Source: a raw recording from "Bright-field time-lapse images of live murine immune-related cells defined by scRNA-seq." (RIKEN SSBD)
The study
The depositors filmed single live mouse cells, then isolated them with an automated cell picker and profiled them by single-cell RNA sequencing, which gave each cell its type. One set covers three cell lines (T cell, leukemia, hematopoietic progenitor); another covers primary blood CD4+ T, CD8+ T and B cells.

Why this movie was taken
It is one of many recordings pairing a cell's label-free images with its sequencing-defined type; it was not chosen for any event. This cell was typed as T cell line; the three lines were imaged as a mixture (inferred from the file name). Greyscale bright field, Nikon Ti2-E, 20x objective, one focal plane; brightness is optical contrast and depends on focus, not a reporter. 30 frames, 1 min apart, 0 to 29 min. The field is a 32 x 32 µm crop, enlarged 4x (bicubic) from 100 x 100 px to 0.08 µm per pixel, so fine detail is limited. Contrast is fixed; no frames were dropped or averaged. The crop appears re-centred on the cell (inferred), so travel cannot be read. No treatment is recorded; medium, temperature and substrate are unknown.

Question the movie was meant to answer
What do this cell's outline, size and internal bright-field texture look like over 29 min, and do they change?

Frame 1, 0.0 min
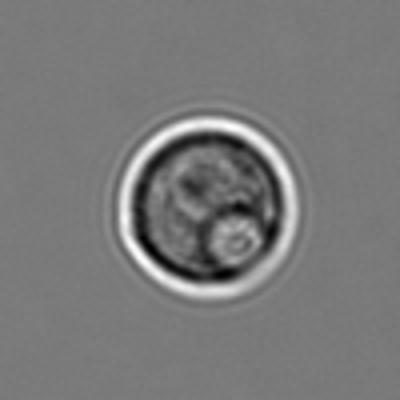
This is a single mouse cell, later typed by its RNA as a T cell line. Such lymphoid cells normally carry a large nucleus inside a thin cytoplasm, with a cortex of actin and myosin under the membrane. Cortical tension rounds an unattached cell; when lymphocytes polarise, actin pushes out a leading edge and myosin contracts the rear. With no label or recorded stimulus, the movie probes the cell's undisturbed behaviour: whether it holds its shape, volume and internal organisation over 29 min.

At the start the cell is rounded and unpolarised, about 12 µm across, with no protrusion or trailing uropod, so cortical tension probably dominates and adhesion is weak. The smooth, unbroken edge gives no sign of blebbing or rupture. Mottled material fills most of the interior and probably includes the nucleus, with a darker central patch that could be a nucleolus, though its border is not resolved.

The unusual part is a round compartment about 4 µm wide, pressed against one side, where the cell's rim contrast weakens. Its edge contrast is reversed relative to the cell's own edge, which suits a fluid-filled vacuole less refractile than cytoplasm. An engulfed body or a bleb lying over the cell remains possible. Whether it reflects stress or macropinocytosis cannot be told from one frame.

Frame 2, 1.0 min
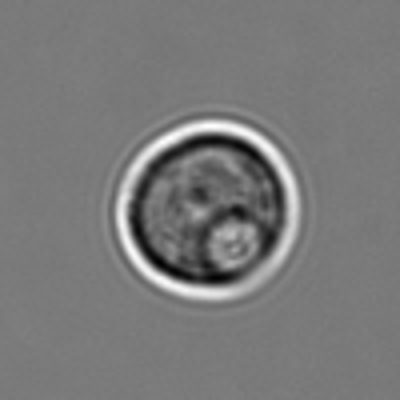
The cell stays rounded, but its cortex is not static: within a minute the side opposite the vacuole-like compartment has flattened slightly, and the flank next to it has rounded outward. The outline is a little less circular, with no distinct protrusion and no clear change in overall size. Uneven actomyosin tension could shift the cell's contents this way at nearly constant volume, though a slight roll of an irregular cell would look similar, and one interval cannot show whether the change will last.

The compartment keeps its size, its place against the membrane and its reversed edge contrast. That persistence fits a stable vacuole or engulfed body better than a short-lived bleb, which in other cells often grows and retracts within a minute or two, but it does not exclude a stalled one.

The mottled interior has rearranged more. The central dark patch is smaller and more compact, which weakens the nucleolus reading unless the cell tilted or shifted in focus.

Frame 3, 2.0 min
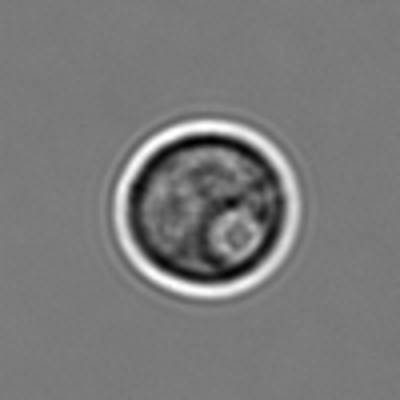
The cell does not fully round up: the local flattening opposite the vacuole-like compartment has eased, but an elongation of about 5% remains at the same overall size. Its long axis has turned by roughly 25° in a minute, in the opposite sense to the compartment, which sweeps about 10° around the cell centre. The asymmetry is thus a shape change that has moved, with no sign of polarisation. Shifting cortical tension could do this, and a simple in-plane roll could not; tilt of an uneven cell remains possible.

Several features changed together, which would suit some tilt. The compartment now sits slightly farther from the nearest edge, the cell's rim there has regained its contrast, and a dark band separates the two. The compartment could also have moved inward through the cytoplasm. Lying fully within the outline, it looks more like an internal vacuole or engulfed body than a bleb at the side, though a bleb above or below the cell remains possible. Its greyer centre could be enclosed material or a focus effect.

The central dark patch has dispersed, further weakening the nucleolus reading, while a dark granule-like spot persists at the compartment's inner border.

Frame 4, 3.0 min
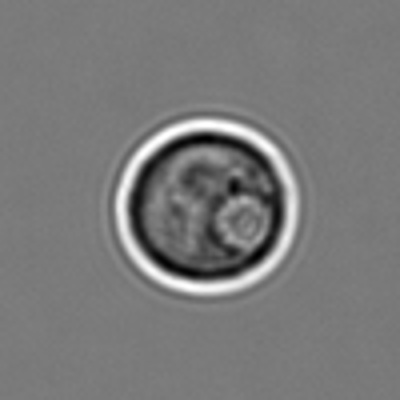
The cell's contents have turned largely as a unit, so the vacuole-like compartment did not move alone. In one minute the compartment has swept about 20° around the cell centre, roughly 1.2 µm, staying beside the periphery, and the surrounding mottled interior turned by nearly the same angle in the same direction. The dark granule-like spot moved with them. The outline did not keep pace: its slight elongation held its direction within a few degrees. That favours contents turning within a cortex that stayed nearly still, by cortical or cytoplasmic flow, over a roll of the whole cell. A roll is not excluded, because contact or flow could impose a fixed shape on a turning cell. The spot also lies farther from the cell centre, so some tilt or independent motion was added.

The compartment is slightly over 4 µm wide and now looks rounder, consistent with a tense, spherical vacuole or engulfed body. Its concentric inner ring could be diffraction rather than enclosed material. The cell remains near-round, unpolarised and essentially unchanged in size.

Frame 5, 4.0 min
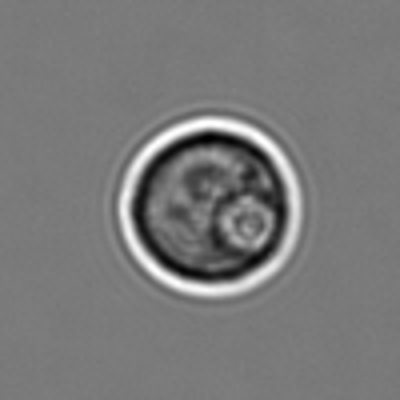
The turn of the cell's contents has nearly stopped. Relative to the cell centre, the vacuole-like compartment, the diffuse dark patch and a small dark spot opposite have all kept nearly the same places. The earlier turn was therefore a brief episode rather than steady spinning, as a short-lived flow inside the cell or a brief push on a weakly attached cell could produce.

Against this quiet background, the dark granule beside the compartment has gone, and a fainter, broader dark body lies closer to the cortex. If it is the same granule, it moved outward about 1.3 µm in a minute, independently of the compartment. Motor transport or passive jostling could do that. Alternatively, the granule left focus while a second, fainter body already near the cortex darkened.

The compartment remains about 4 µm wide, and its inner ring is crisper. A modest focus change could explain this, so it is not clear evidence of enclosed material. The cell stays unpolarised and about the same size, with only slight angularity of the outline.

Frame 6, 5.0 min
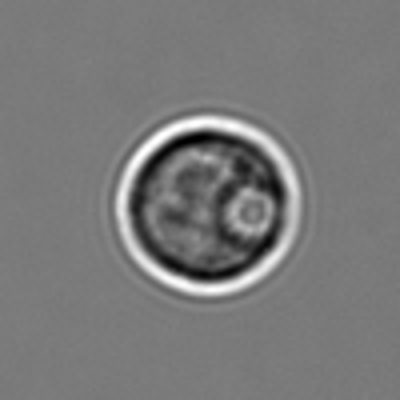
The cell's contents are turning as a unit again, so the turn seen at 3 min was not an isolated episode; movement is intermittent. Relative to the cell centre, the vacuole-like compartment swept about 15° (roughly 0.9 µm) along the periphery, and the rest of the interior, including the dark body near the cortex, the diffuse patch and the spot opposite, turned the same way by about 12°. Motors carrying separate organelles would be unlikely to keep this arrangement. The outline again kept its direction within a few degrees while the contents turned, so movement of the contents beneath a nearly stationary cortex gains support over rolling of the whole cell, although a shape imposed from outside could also stay put during a roll.

The near-cortex body kept its radial distance while darkening and sharpening. It is thus a persistent structure whose contrast varies, probably with height, so the apparent outward jump at 4 min remains uncertain. The compartment is still a little under 4 µm wide, with a smoother inner ring that again suits focus or tilt. The cell keeps its size and extends no protrusion; a faint shoulder beside the compartment is too slight to indicate polarisation.

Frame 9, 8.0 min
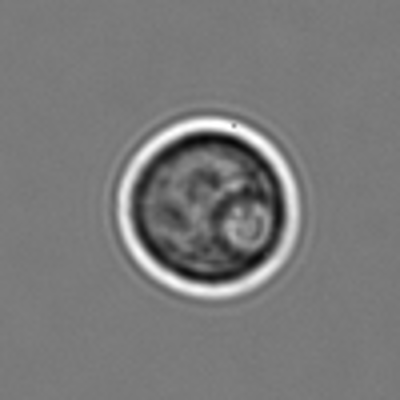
The cell's contents reverse their turn. After a few degrees more in the earlier direction during the first minute, the vacuole-like compartment swings back about 12° around the cell centre in the second minute and about 7° in the third, giving up nearly 20° of the angle it had gained. Most of the interior turns back with it by similar angles, so the contents again move nearly as a unit. Directed transport of the compartment alone does not fit such a shared reversal. The outline does not turn in the first minute of the return, which again suits contents moving inside a nearly still cortex; drift of a loosely held cell remains possible.

The outline becomes angular beside the compartment at 6 min, with a shoulder that smooths by 8 min without a lasting protrusion, probably as cortical tension evens out. A slight overall elongation of about 4% remains, and overall size barely changes.

The near-cortex dark body no longer forms one compact patch, either dispersing or leaving focus. The compartment stays about 4 µm wide, but its inner ring is now broken and off-centre. Simple diffraction from a uniform sphere should be more symmetrical, so enclosed material gains some support, although overlying cytoplasm could produce the same pattern.

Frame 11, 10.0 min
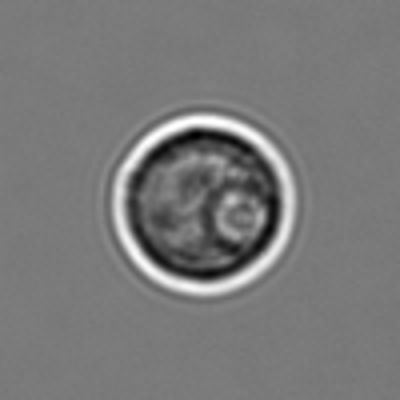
The cell's contents turn forward again, but slowly. Over two minutes the vacuole-like compartment shifts only about 5-7° around the cell centre, in the sense opposite to the 6-8 min return, and most of the interior turns about as far in the same sense. The change of direction shows that the contents rock rather than turn steadily. In the second minute the compartment also ends about 0.3 µm closer to the cell centre, which slight tilt or local movement could explain.

The cortex makes small, shifting deformations: at 9 min the edge flattens beside the compartment, and by 10 min that flank has rounded while the far upper flank is slightly angular. Local changes in cortical tension could do this, as could rolling of an uneven cell. Size holds, with no protrusion.

Dark material near the cortex sharpens into a band at 9 min and fades by 10 min. If it is the earlier near-cortex body, passing through focus is likelier than dispersal. The compartment's inner ring is again more complete and nearly concentric, weakening the support I gave to enclosed material at 8 min.

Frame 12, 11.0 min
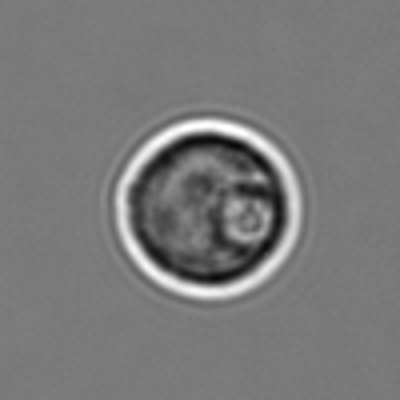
The cell's contents have paused again. Relative to the cell centre, the diffuse patch has barely moved, while the vacuole-like compartment and the spot opposite shift only a few degrees, in opposing senses. That is not a whole-cell roll in the focal plane, though a slight tilt is possible.

The clearest change is beside the compartment, where the dark material near the cortex sharpens into a band about 2 µm long that reaches the cell's rim. A similar band appeared at 9 min and faded, and the dark material was already here a minute ago. A persistent cytoplasmic wedge or organelle cluster returning to focus is therefore likelier than new assembly. The adjacent flank flattens again without a protrusion, as small cortical tension changes or tilt could cause.

The compartment remains about 4 µm wide, but its inner ring has narrowed and sits slightly toward the cortex. Focus alone could narrow it, so enclosed material remains unproven. Cell size holds.

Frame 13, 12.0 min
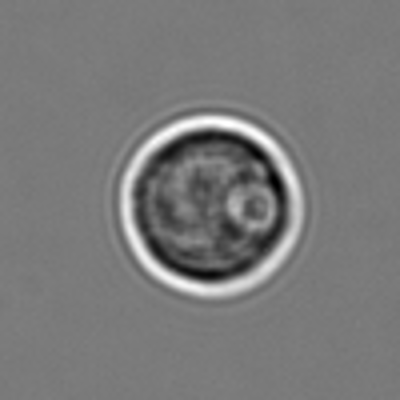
The cell's contents rearrange unevenly rather than turning as one body. Relative to the cell centre, the vacuole-like compartment sweeps about 15° (roughly 0.9 µm) along the periphery, while the diffuse patch stays nearly put and the spot opposite shifts slightly in the opposing rotational sense. That argues against a simple in-plane roll; slight tilt plus local movement of the compartment is more likely.

The dark band beside the compartment has again lost its link to the rim, leaving a compact dark body farther inward. Band and body have now alternated repeatedly, so a persistent structure passing through focus or reorienting remains likelier than assembly and dispersal.

The compartment's inner ring has become a greyer, broader area, again offset toward the cortex. Repeated offset modestly favours enclosed material, though tilt or overlying cytoplasm could also cause it. The cortex forms a blunt shoulder beside the compartment, with a flatter flank next to it, but no protrusion, and overall size holds.

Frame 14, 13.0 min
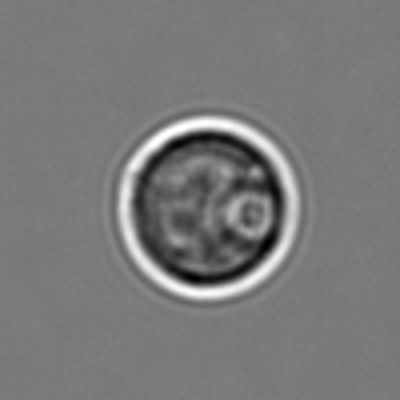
The cell's contents swing back. The vacuole-like compartment returns about 7° around the cell centre at nearly the same radial distance, reversing part of its 12 min sweep, and much of the interior shifts the same way by a similar average angle. The match is loose: the small bright spot near the cortex barely moves, and the mottled interior opposite changes too much to match feature by feature, with a compact dark patch now standing out there. Tilt could bring different material into focus during a partly shared turn; reorganisation of the nucleus is not needed to explain it.

The dark material between the compartment and the bright spot again forms a band reaching the rim, another return that fits a persistent structure. The compartment's inner ring is more complete around a greyer centre, though still slightly offset toward the cortex, so enclosed material gains no further support.

The cortex has smoothed the blunt shoulder seen at 12 min, leaving a rounder cell with a slight angle on the far upper flank. Its overall size holds, and there is still no protrusion or sign of polarisation.

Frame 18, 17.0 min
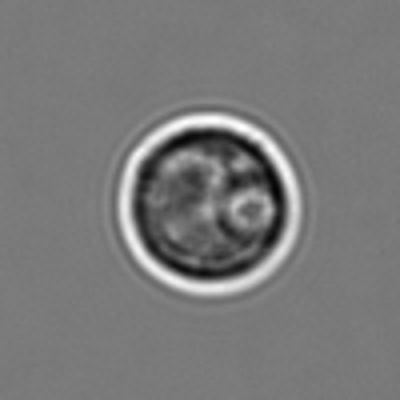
The cell's contents rock back and forth without net turning. The vacuole-like compartment swings by about 7-10° each minute, changing direction repeatedly, and ends almost where it began; the interior around it rocks in the same sense, in most minutes by a similar angle. Shared reversals do not fit directed transport of the compartment. The blunt angle on the far upper flank keeps its place on the outline from 14 min while the contents swing, so the cortex probably does not rock with them; flow or loose coupling inside the cell then fits better than a wobble of the whole cell, unless outside contact holds that shape.

As the contents rock, a large rounded domain beside the compartment becomes better outlined. From 15 min it shows a bright margin, with dark cytoplasm between its inner flank and the compartment. It is probably the nucleus, displaced toward the opposite side, though no label confirms this. A dark patch stays in its upper part throughout and is a better nucleolus candidate than the earlier central patch. The compact patch noted at 13 min fades, as expected if tilt or focus had revealed it.

The compartment is about 3.7 µm wide; its inner ring is nearly concentric until 16 min, then irregular, leaving its contents unresolved. The cell extends no protrusion and keeps its size.

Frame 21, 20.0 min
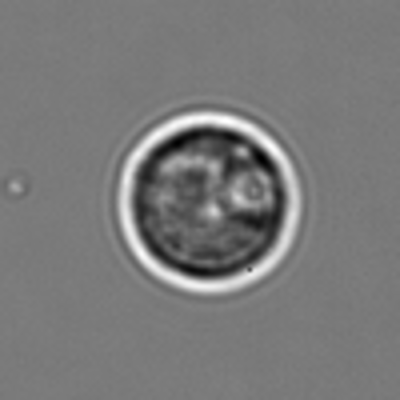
The vacuole-like compartment moves relative to its neighbours instead of turning with the whole cell. It sweeps about 25° along the periphery (roughly 1.5 µm) between 17 and 19 min, then stops or reverses by a few degrees. The upper margin of the presumed nucleus, its dark patch and the bright spot near the cell centre barely shift, so a rigid in-plane roll cannot explain this. Dark cytoplasm appears as a wedge behind the compartment, as if filling the space it left. Motor transport or cytoplasmic flow around the nucleus could move it, but out-of-plane tilt probably contributes: the lower half of the nuclear domain loses its clear border to fine mottling. The wobble I favoured at 17 min is therefore not sufficient for this interval.

The compartment's inner ring is small and sits toward the cortex in three consecutive frames, again modestly favouring enclosed material, though tilt could offset it.

The cortex flattens slightly opposite the compartment at 19 min and recovers. Cell size holds, without protrusion.

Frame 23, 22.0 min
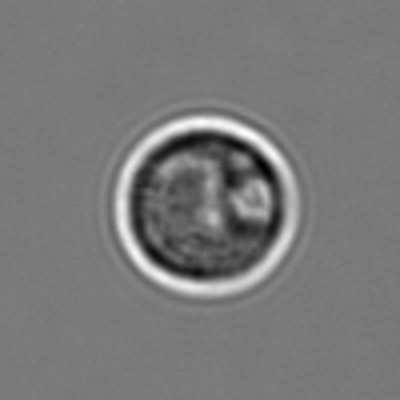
The presumed nucleus and the vacuole-like compartment now look like separate bodies with cytoplasm between them. The nuclear margin facing the compartment becomes a nearly continuous bright flank running to the spot near the cell centre, and a dark gap widens beside it. The nuclear reading gains modest support, although its lower border is still lost in fine mottling and the nucleolus candidate has become a broad, diffuse patch. Slight tilt or focus change could reveal the flank without any nuclear movement.

The compartment swings back about 10° around the cell centre by 21 min, undoing part of its 17-19 min sweep, and then stops. It lies slightly closer to the cortex, where the rim's contrast weakens, as it did at the start. The rest of the interior turns back about half as far and then recovers, so local movement or tilt adds to any shared turn. The compartment now looks angular, with an irregular interior, and measures about 3.3 µm across, against about 4 µm at the start. Material pressing on or overlying it, a shift in height, or real loss of volume could each narrow it; its contents remain unresolved.

The cortex forms a blunt corner beside the compartment at 21 min and largely rounds up within a minute. Cell size holds, without protrusion.

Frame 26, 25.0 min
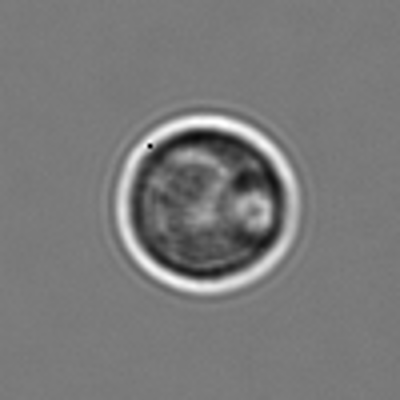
The cell's contents pause and then turn back together, so the movement is again intermittent. From 22 to 24 min the vacuole-like compartment barely moves around the cell centre. In the next minute it sweeps about 17° along the periphery, roughly 1.1 µm, in the direction opposite to its 17-19 min advance. The bright flank of the presumed nucleus, its upper corner and the rest of the interior turn the same way by about 15°. This shared turn rules out transport of the compartment alone, unlike the 17-19 min episode. The outline does not clearly turn in that minute, so movement inside the cortex fits at least as well as a roll of a loosely held cell. Changing texture suggests some tilt as well.

The nuclear margin is now a smoother arc, modestly supporting a rounded nucleus, though its lower border remains uncertain. Dark cytoplasm lies mainly ahead of the compartment until 24 min and behind it at 25 min, so tilt could again be exposing different material. The compartment, still a little over 3 µm wide, looks rounder, weakening the idea of a fixed angular shape. The cell keeps its size and extends no protrusion; the one-pixel dark dot at the rim is probably a camera artefact, not a granule.

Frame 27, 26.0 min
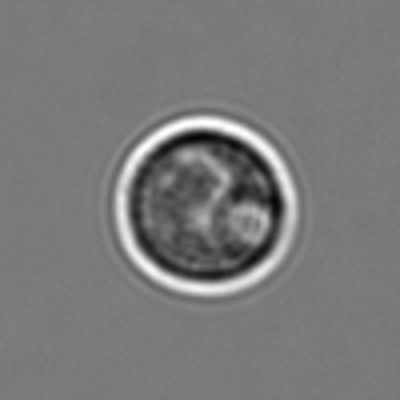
The cell's contents keep turning in the same direction as a minute ago, and this time they move almost as a unit. The vacuole-like compartment sweeps about 13° around the cell centre, roughly 0.8 µm, at nearly constant radius. The dark cytoplasm behind it, the bright spot near the cortex and the corner of the presumed nucleus turn by similar angles. Continued rolling of a loosely held cell explains this shared motion best, although the upper nuclear margin and the spot near the centre shift little, so some tilt or local rearrangement remains likely.

The nuclear flank facing the compartment is now thinner, sharper and bent inward below a distinct corner. That weakens the smooth, rounded reading at 25 min; an indented or folded nucleus is possible, but focus could also have exposed this border.

Short stripes replace the compartment's inner ring, at the limit of resolution, so its contents stay unresolved. The cell keeps its size and extends no protrusion. The dark dot at the rim is gone, as expected of an artefact.

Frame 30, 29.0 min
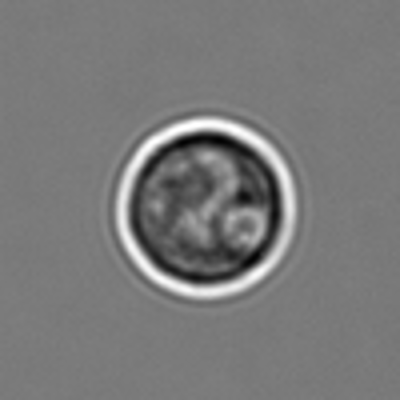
The presumed nucleus and most of the cell's interior keep turning after the 25-26 min turn, while the vacuole-like compartment nearly stops. Over three minutes the interior turns roughly 20° further in the same direction, slowing toward the end. The compartment rocks by only a few degrees and ends about 7° farther along the periphery and slightly inward. The two therefore slide past each other, as at 17-19 min but with the roles exchanged. Rolling of a rigid cell cannot do this; movement of nucleus and cytoplasm around a compartment held near the cortex could, and tilt could add to it.

The bright flank of the presumed nucleus stays bent inward below its corner in every frame, though broader by 29 min. That persistence modestly favours an indented or lobed nucleus over a momentary focus effect. Cytoplasm beside the compartment again shows a compact dark body, probably the recurring structure returning to focus. The compartment's inner ring returns, distorts at 28 min and returns again, so its contents remain unresolved.

The cortex becomes slightly angular without protruding, and the cell is nearly circular at 29 min. Over 29 min it has kept its size and near-round outline. The compartment has persisted, which makes a transient bleb unlikely, but its apparent width has fallen from about 4 to about 3.5 µm. Nothing shows polarisation, division or rupture.

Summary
This unattached-looking T-line cell kept a near-round cortex, probably through actomyosin tension, while its contents moved in short bouts. It stayed about 12 µm across, up to 5% longer than wide, with small flattenings or blunt corners and no lasting protrusion. A round compartment, probably a vacuole or an engulfed body, persisted throughout beside the periphery; its apparent width fell from about 4 µm to about 3.3 µm by 21-26 min and was about 3.5 µm at 29 min. It went forward about 45° by 6 min, back nearly 20° by 8 min, rocked between 12 and 17 min, reached about 65-70° from its start by 19-20 min, then returned about 45° by 29 min. Its distance from the cell centre varied only between about 3.2 and 3.9 µm.

At 3, 5, 6-8, 16-17 and 25 min the compartment and most of the interior turned together. At 12 and 17-19 min the compartment moved while its neighbours hardly did, and at 26-29 min the interior turned about 20° while the compartment nearly stopped. The outline did not turn with the contents at 3, 5 or 25 min, and a blunt corner stayed put from 14 to 22 min; only at 26 min did the outline clearly follow. Contents moving inside a nearly still cortex therefore explain more than rolling of the whole cell, but tilt and a shape held by outside contact remain possible. From 15 min a large domain, probably the nucleus, became better outlined; its flank bent inward at 26-29 min.

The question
The movie answers this partly. Outline and size are answered clearly in two dimensions: the cell is near-round and about 12 µm across throughout, with small deformations; it is closest to circular at 0 and 29 min. Volume cannot be measured from one focal plane. The internal texture does change: fine mottling with a central dark patch at 0 min gives way to a bright, bent flank and broader patches by 29 min, and dark material beside the compartment repeatedly changes form. Whether organelles truly reorganised is not settled, because tilt and focus would also alter this contrast. The compartment is the most stable internal feature, though it narrows.

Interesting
1. The compartment lasted at least 29 min. It could be a vacuole from macropinocytosis, which mouse T cells are known to perform (PMC6954116), a stress vacuole, or an engulfed body. Another cell of this T line in the same set carries at least two bodies of the same look, one larger, which favours a vacuole. I am fairly sure it is not a transient bleb, but unsure of its contents, whether it is fully enclosed, and whether the narrowing is shrinkage or a change of height or focus. Dextran uptake, a membrane dye, LAMP1 labelling and z-stacks would test this.

2. The compartment moved back and forth around the cell, sometimes with the rest of the interior and sometimes past it. This could be cortical or motor-driven flow within the cell, or passive rolling with tilt. The still outline favours internal movement in several bouts; my confidence is moderate. Membrane-bound beads and a nuclear dye, filmed in 3D with and without flow or cytoskeletal inhibitors, would separate these.

3. The presumed nucleus appears displaced and indented on the side facing the compartment. The compartment might press on it, or the nucleus might be naturally lobed. My confidence is low to moderate. 3D imaging of DNA and lamin in cells with and without such compartments would test it.

